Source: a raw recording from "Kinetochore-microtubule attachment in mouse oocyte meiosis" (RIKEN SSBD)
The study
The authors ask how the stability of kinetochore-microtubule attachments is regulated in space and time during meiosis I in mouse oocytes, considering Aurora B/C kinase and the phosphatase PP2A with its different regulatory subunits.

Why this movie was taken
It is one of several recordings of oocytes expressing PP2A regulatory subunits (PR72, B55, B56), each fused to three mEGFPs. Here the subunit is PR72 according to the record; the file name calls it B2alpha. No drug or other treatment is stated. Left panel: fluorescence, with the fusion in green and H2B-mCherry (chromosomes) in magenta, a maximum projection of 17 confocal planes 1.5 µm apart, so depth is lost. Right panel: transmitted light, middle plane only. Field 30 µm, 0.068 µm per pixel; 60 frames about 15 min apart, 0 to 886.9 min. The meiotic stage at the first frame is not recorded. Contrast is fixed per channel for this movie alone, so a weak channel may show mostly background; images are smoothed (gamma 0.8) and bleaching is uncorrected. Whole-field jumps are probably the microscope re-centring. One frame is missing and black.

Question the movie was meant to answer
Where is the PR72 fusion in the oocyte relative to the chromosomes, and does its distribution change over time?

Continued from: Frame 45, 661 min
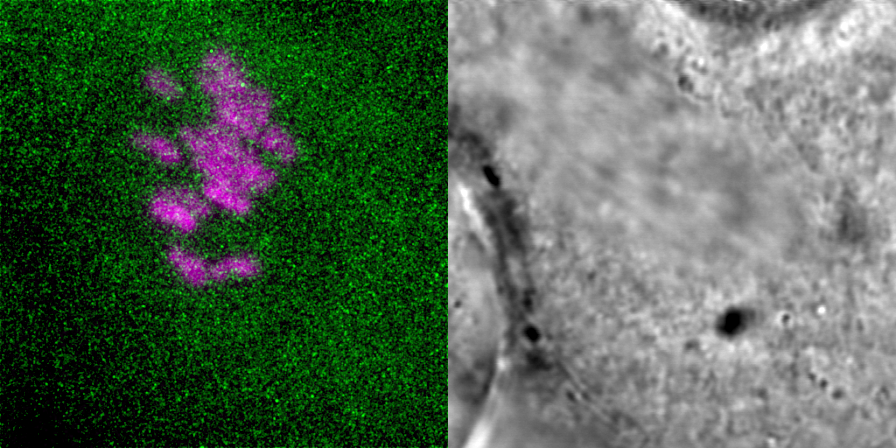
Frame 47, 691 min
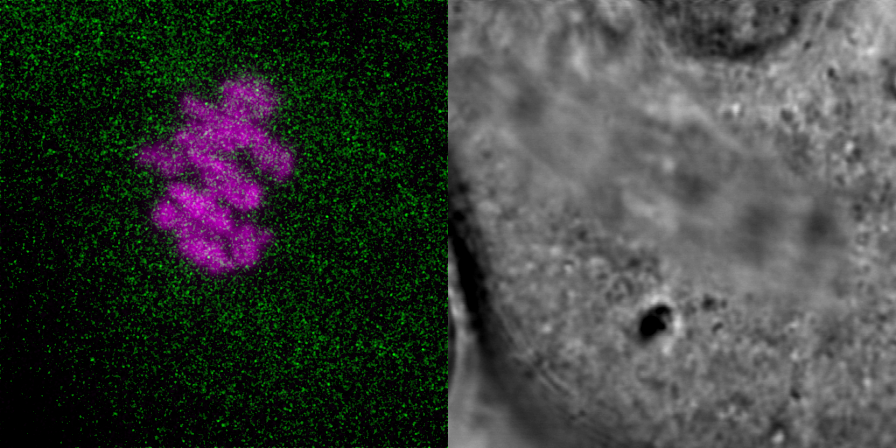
The oocyte is completing most of its congression, pulling outlying chromosomes into one group near the spindle's middle. Along the oblique axis the H2B-mCherry set shortens from about 14 to 11 µm by 676 min and to about 10.5 µm by 691 min; across it, the width falls only slightly, from about 13 to 12 µm. The separate outliers of 661 min join by 676 min, so the inward movement was fastest first. It is nearly complete about 75 min after chromosomes first came loose from the mass, close to the 70 ± 20 min reported for individualisation and congression in prometaphase II of other mouse oocytes (PMC6680117). Several bodies about 4 by 2 µm now lie parallel to the granule-poor zone, consistent with tension along the spindle. The group is still too deep for a tight edge-on plate, unless tilt broadens it.

These bodies are large for single dyads and are probably overlapping ones. The summed H2B-mCherry signal is still well below its value before anaphase, so a single homologue set in meiosis II remains the better reading.

PR72 shows no paired foci as chromosomes align. Its signal drops throughout the cytoplasm, probably through depth, focus or bleaching rather than relocation; scattered specks over chromosomes do not establish recruitment.

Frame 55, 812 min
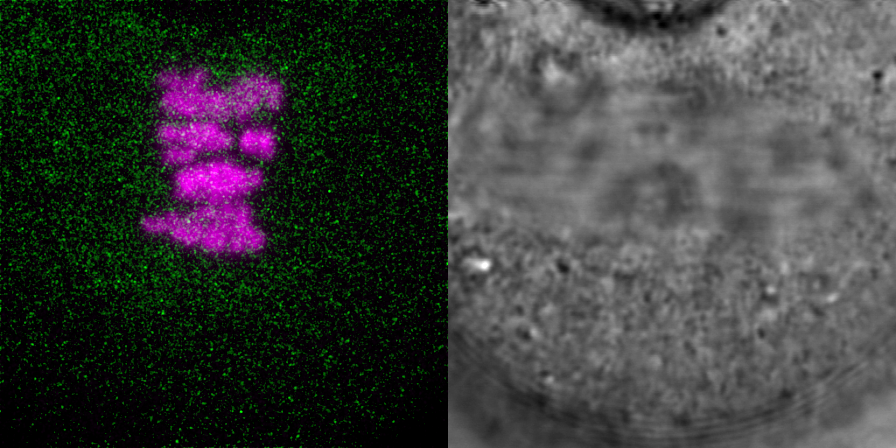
The oocyte has probably assembled a metaphase II plate after a temporary setback. At 707 min two chromosomes sit poleward of the group: one rejoins by 722 min, while the other stays about 2 µm out until 752 min and is back by 767 min. Released and remade attachments, with Aurora B/C favouring release, could explain this. The H2B-mCherry set then tightens to about 8 µm along the axis by 812 min, excluding one protruding tip, and about 13 µm across.

From 767 min the chromosomes and the streaked, granule-poor zone share a new direction, so the spindle has turned as a unit. Parallel bodies up to 6 by 2.7 µm are probably several overlapping dyads under tension, since only one homologue set appears to be present. The stragglers make alignment slow: about 200 min have passed since chromosomes first left the mass, against 70 ± 20 min in other mouse oocytes (PMC6680117).

PR72 forms no paired foci on the aligned chromosomes. Along the plate it is somewhat weaker near the spindle's middle than in the cytoplasm just beyond the plate's two ends, which fits weak spindle exclusion, but it also fades toward the oocyte's edge and the spindle poles, so geometry contributes.

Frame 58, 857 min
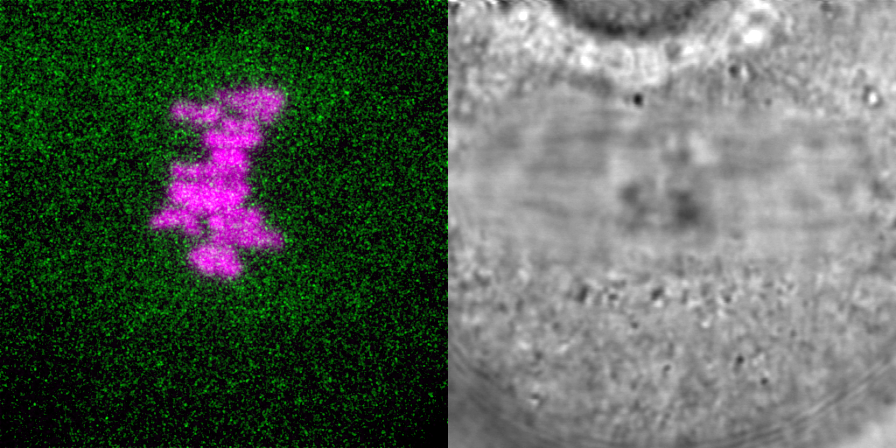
The oocyte is holding a metaphase II-like plate while individual chromosomes shift within it; no poleward separation occurs. A small body about 2 µm across, set apart toward one pole at 812 and 827 min, touches the main H2B-mCherry mass by 842 min and is no longer distinct by 857 min. Meanwhile another, at the plate's edge, comes apart toward the opposite pole by 842 min and remains offset. The set stays about 13 µm across, but part of its middle narrows to about 2.3 µm along the axis. Balanced pulling probably holds the plate as attachments are adjusted, though overlap or tilt could alter its outline. Long streaks through the granule-poor zone fit an aligned spindle.

Nearly 6 hours have passed since homologues began to separate, so this hold is most likely the normal cytostatic-factor arrest at metaphase II, which other mouse eggs keep until activation. The chromosomes still overlap too much to count.

PR72 signal brightens throughout the cytoplasm by 857 min, and specks over chromosomes become more visible with it. Without paired foci, this does not show recruitment; the spindle's middle remains dimmer than the cytoplasm on either side of it.

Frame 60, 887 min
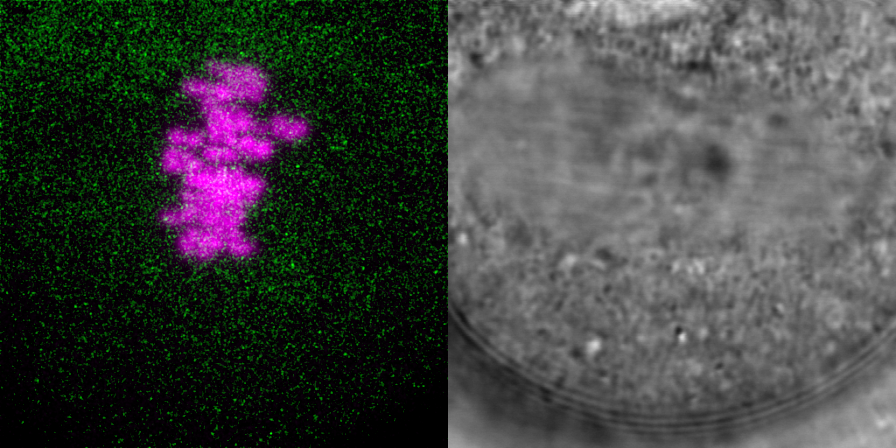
The oocyte holds its metaphase-like plate to the end of the recording, but one chromosome loses its alignment. At 872 min the H2B-mCherry set draws in along the spindle axis from about 9 to 7.3 µm and forms nearly parallel bars, with the body offset at 857 min no longer distinct. By 887 min another body, about 2.5 by 1.8 µm, lies some 4.5 µm toward one pole from the plate's middle, joined to it only by faint signal. A released attachment or unequal pulling could explain this, though 15-minute sampling hides the route.

The rest stays about 7.6 µm deep, and no opposite set separates, so this is not synchronous anaphase. The streaked, granule-poor zone remains over 25 µm long, so the spindle probably persists, as expected in an egg arrested at metaphase II.

PR72 dims broadly at 872 min and recovers mainly on one cytoplasmic side, probably through depth or focus. Specks over chromosomes form no paired foci. Across the movie, PR72's clearest redistribution remains its entry into the nuclear space at envelope breakdown, followed by its partial exclusion from the spindle zone; weak chromosomal binding could be hidden by noise.

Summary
The oocyte starts in prophase I, its envelope keeping cytoplasmic PR72 away from the chromatin. Between 30 and 45 min the envelope and nucleolus disappear, PR72 enters, and condensation begins. By 150 min about 19 compact H2B-mCherry bodies are distinguishable, probably bivalents. From 180 to 301 min many lengthen and share an axis, probably under tension from a bipolar spindle. They draw together until 391 min and keep shifting; from 451 min they look rounder in a round granule-poor zone, probably a spindle and plate seen nearly end-on.

At 511 min more than 30 smaller bodies appear, and by 526 min the set in view holds about half of the earlier H2B signal, so anaphase I has probably separated homologues along the imaging depth. A compact mass persists from 541 to 601 min, loosens into a 26 µm band by 631 min, and gathers into a plate by 812 min, as in prometaphase and metaphase II. A rounded body outside the oocyte, with a faint H2B patch at 646 min, is probably the first polar body. The plate persists to 887 min, probably in metaphase II arrest, with one chromosome offset. Late chromosomes were never countable.

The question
The movie answers partly. PR72 is cytoplasmic and largely excluded from the nucleus at 0 min, and diffuse throughout the former nuclear space by 45 min. That entry is its clearest redistribution. A second, weaker one follows: from about 346 min it is dimmer over the spindle zone, and at 451 min, viewed end-on, its signal on the chromosomes is more than a third below that of cytoplasm just outside. A second oocyte expressing PR72 shows the same when its spindle is seen end-on. The contrast is weak when the spindle lies side-on late in the movie.

At no sampled time does PR72 show convincing chromosome-wide enrichment or paired kinetochore-like foci. Strong chromosomal recruitment is unlikely, but weak or brief binding could be hidden in noise: B56, known to act at kinetochores, shows no clear foci either in one comparable recording. No kinetochore or spindle marker is present.

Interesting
The chromosomes collapse into a mass about 7 µm wide, then spread to 26 µm between 586 and 631 min before congressing again. This fits telophase I followed by building of a second spindle; in other mouse oocytes prometaphase II chromosomes reach up to 15 µm from their centre (PMC6680117). Confidence is fairly high. Full-depth imaging with tubulin and kinetochore markers would count chromosomes and confirm the polar body's partner set.

One chromosome sits about 4.5 µm from the plate's middle at 887 min, after earlier outliers had rejoined. It may reflect an unstable attachment and a risk of aneuploidy, or a tilted view. Confidence is low to moderate. Kinetochore tracking every minute, with cold-stable microtubule staining, would test this.

The PR72-dim region matches the granule-poor spindle zone, most clearly at 451 to 496 min. Spindle or membrane crowding might exclude the large fusion. Confidence in the dimming is moderate, in its cause low. Comparing PR72 with triple mEGFP alone and a similar-sized inert dextran, before and after nocodazole, would separate exclusion from optical effects.

